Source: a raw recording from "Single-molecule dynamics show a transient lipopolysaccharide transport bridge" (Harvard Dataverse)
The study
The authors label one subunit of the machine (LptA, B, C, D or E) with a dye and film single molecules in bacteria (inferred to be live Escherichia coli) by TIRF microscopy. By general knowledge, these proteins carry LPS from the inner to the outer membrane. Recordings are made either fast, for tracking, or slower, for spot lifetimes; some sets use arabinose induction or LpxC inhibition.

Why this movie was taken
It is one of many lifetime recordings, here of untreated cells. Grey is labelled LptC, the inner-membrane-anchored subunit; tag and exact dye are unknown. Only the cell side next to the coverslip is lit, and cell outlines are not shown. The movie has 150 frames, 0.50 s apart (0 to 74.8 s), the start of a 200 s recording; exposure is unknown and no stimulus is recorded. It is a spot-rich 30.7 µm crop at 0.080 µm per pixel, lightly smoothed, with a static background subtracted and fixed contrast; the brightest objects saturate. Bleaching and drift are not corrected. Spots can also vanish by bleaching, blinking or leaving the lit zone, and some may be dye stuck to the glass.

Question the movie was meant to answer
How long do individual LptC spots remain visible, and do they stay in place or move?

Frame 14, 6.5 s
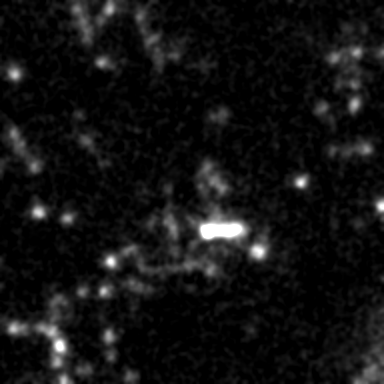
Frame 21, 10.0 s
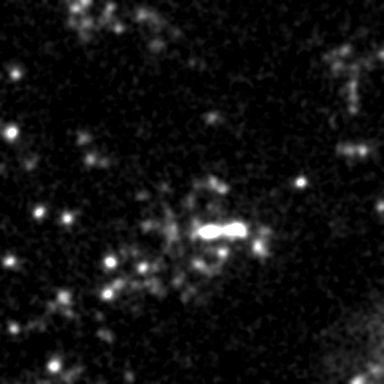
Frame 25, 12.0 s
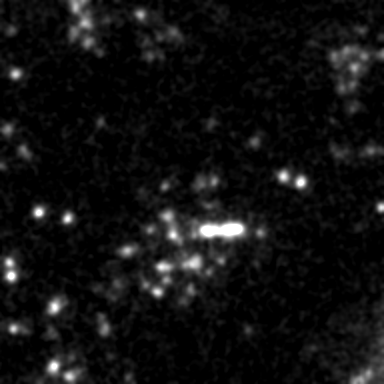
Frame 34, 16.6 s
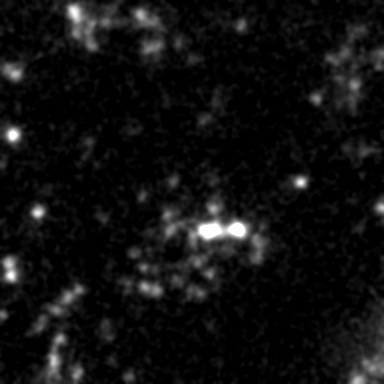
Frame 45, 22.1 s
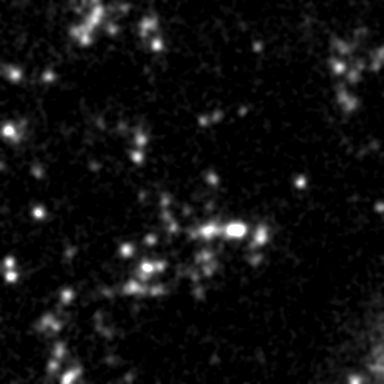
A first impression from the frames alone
Two fixed sites inside the mobile LptC patch are filled again and again to the last frame. The notes describe several separate arrivals here. Compared across the close-ups, they fall on the same two places within roughly 0.2 µm by eye. The outer site is lit at 6.0-10.5, 34.1-38.2, 44.7-48.7 and about 63-75 s. The inner site is lit at 12.0, 21.1-24.6, 44.7-46.7, about 60-67 and 72-75 s, ranging from faint to saturated (63.3 s). Both are occupied at 74.8 s, while surrounding signal rearranges every half second. This extends the site-reuse point in the summary to a pair of docking places. LptC diffusing in the inner membrane could repeatedly meet immobile LptD/E, so a short stay at a reused site would be an off-and-on cycle rather than a failed bridge (inference). Long dye blinking, sticky glass, or a spot where the cell touches the coverslip could also do it, and crowding raises chance overlap.

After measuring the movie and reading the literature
One flickering fixed dot beside a mobile patch
Of two places said to be refilled again and again by a bacterial transport protein, one is a fixed dot that switches on and off much as dots away from clear cell signal also do, and the other is a small area where the label wanders and sometimes pauses.

Not run, because the material is absent: a dye-only control, known blink times, LptD in a second colour, cell outlines and the full 200 s. The cause of what follows is therefore untested.

LptC sits in the inner membrane and is thought to join a bridge to LptD/E in the outer membrane. Fixed places refilled by passing LptC could be turnover at a standing dock. The reader proposed two, 1.5 µm apart. One of two is confirmed as a fixed point.

The outer point lights in four periods: 4.0-10.5, weakly 28-31, 33-49.5 and 54.5-74.5 s. Its seven epoch centres agree within 70 nm, and 92% of lit-frame peaks fall within 0.2 µm, like isolated static spots (86-100%). The first period is at least 2.7 times brighter than later ones, and a faint point remains after it.

The inner place is a small elongated patch. My first test treated it unfairly by using all its frames. In the reader's own visits, 66% of peaks fall within 0.2 µm; 9.7% of 196 random places in mobile areas do as well. Visit medians differ by up to 0.33 µm. This goes partly against my reading: some reuse of one end is possible, but it is not significant. The simplest account is LptC moving and pausing in a small lit area (inference).

Does the outer point need a dock? Across six movies, static spots that go dark for 2 s or more and relight follow 12 of 435 events in cell-like places and 9 of 263 in background-like ones (p = 0.65), or 12 of 435 and 7 of 259 without this site (p = 1.0). Re-lit spots occur in 4 of 5 other movies. This gives no sign that relighting is specific to cells, but the split misjudges dim cells, the outer site's quiet level overlaps theirs, the detector misses stays in moving signal, and the interval allows a modest excess.

Dyes on glass are reported to switch off for up to hundreds of seconds (PMC10821931). One switching emitter or small dye cluster is the best account (about 55%); fresh arrivals at a sticky spot come next (25%); LptC re-docking is possible (15%).

Both places went dark together at 50-54 s, perhaps a shared cell part lifting, but p is 0.25 over the full movie and the effect was noticed afterwards.

The 2x enlargement and smoothing limit nanometre claims, clipping hides the bright level, and the 75 s excerpt cuts off-times; none of these creates on/off switching. The source paper could not be opened. Nothing new is shown: the observation is half right, and docking is neither supported nor excluded.

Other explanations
1. New LptC molecules re-docking on a fixed LptD/E partner, outer site, about 15%. For: precise reuse, mobile LptC nearby. Against: point-like residue while nominally off, no clear surrounding mobile signal, similar relighting in background-like places. The inner site offers weak, non-significant support (9.7% of random places do as well).
2. Separate particles or dye landing on one sticky spot, about 25%. For: static events of at least 10 frames active per 7.5 s bin rise from 20 to 48, then 35 in the last bin; background ones from 5 to 14, then 7. Against: does not itself explain the residue.
3. Other or unknown, about 5% (sum with the 55% lead = 100%).
4. A shared cell part leaving the lit zone at 50-54 s. For: both places go dark and return within 1-2 frames. Against: shift test p 0.25 whole movie, 0.02 late part chosen afterwards; spots at (93,293) and (134,308) did not dim, although the cell area at (125,287) fell to 0.34. Not established.
5. Chance overlap: implausible for the isolated outer point; not excluded for the inner one. On-cell coincident pairs exceed the local-shift null (44 against 3.8; background 3 against 0.4), but broken tracks inflate them.
6. Drift, repeated frames, focus loss: not supported.

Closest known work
Nearest that I opened: PMC10821931 (passages). It reports that xanthene dyes immobilised on glass had on and off events from tens of ms to hundreds of seconds, and it analyses several intensity levels per trace. Same: a fixed point, multi-second on/off, more than one level. Differs: bare dyes on glass; our dye is unknown. Left as new: nothing shown; only the untested possibility that the outer point is a reused bridge site.
PMC7536177 (passages): single photoswitchable or photoactivatable labels reappear over seconds and mimic clusters; PALM conditions differ.
PMC13742822 (opened; no match for the search words): LptC-LptH structure, no site reuse.
PMC11912417 (search result only): immobile outer-membrane proteins and LPS; not LptC re-docking.
PMC10842706: could not be opened.

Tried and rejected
Unequal frame choice in a check (35% against 90%): withdrawn and replaced by a check.
First cell/background split from frame differences: rejected because blinking spots raise that map. The replacement still misjudges dim cells; conclusions held at three limits and without the outer site.
Coincident pair counts: not used, inflated by broken tracks.
Shared 50-54 s gap: not significant over the whole movie.
Detector check: it found the bright, 33-49.5 and 54.5-74.5 s outer stays, missed the weak 28-31 s one, and found only one inner stay, missing the visible 62.5-67 s one. It therefore undercounts stays in mobile areas and may bias the pooled comparison against cells.
Display and excerpting: the 2x enlargement and smoothing limit the meaning of the 11 nm figure (one camera pixel is 160 nm); clipping hides the true bright level; the 75 s excerpt cannot give complete off-times. A static background and a fixed crop cannot by themselves create on/off switching at one point. No time averaging was used for the traces; epoch centres are from averaged frames, but single-frame peaks agree.

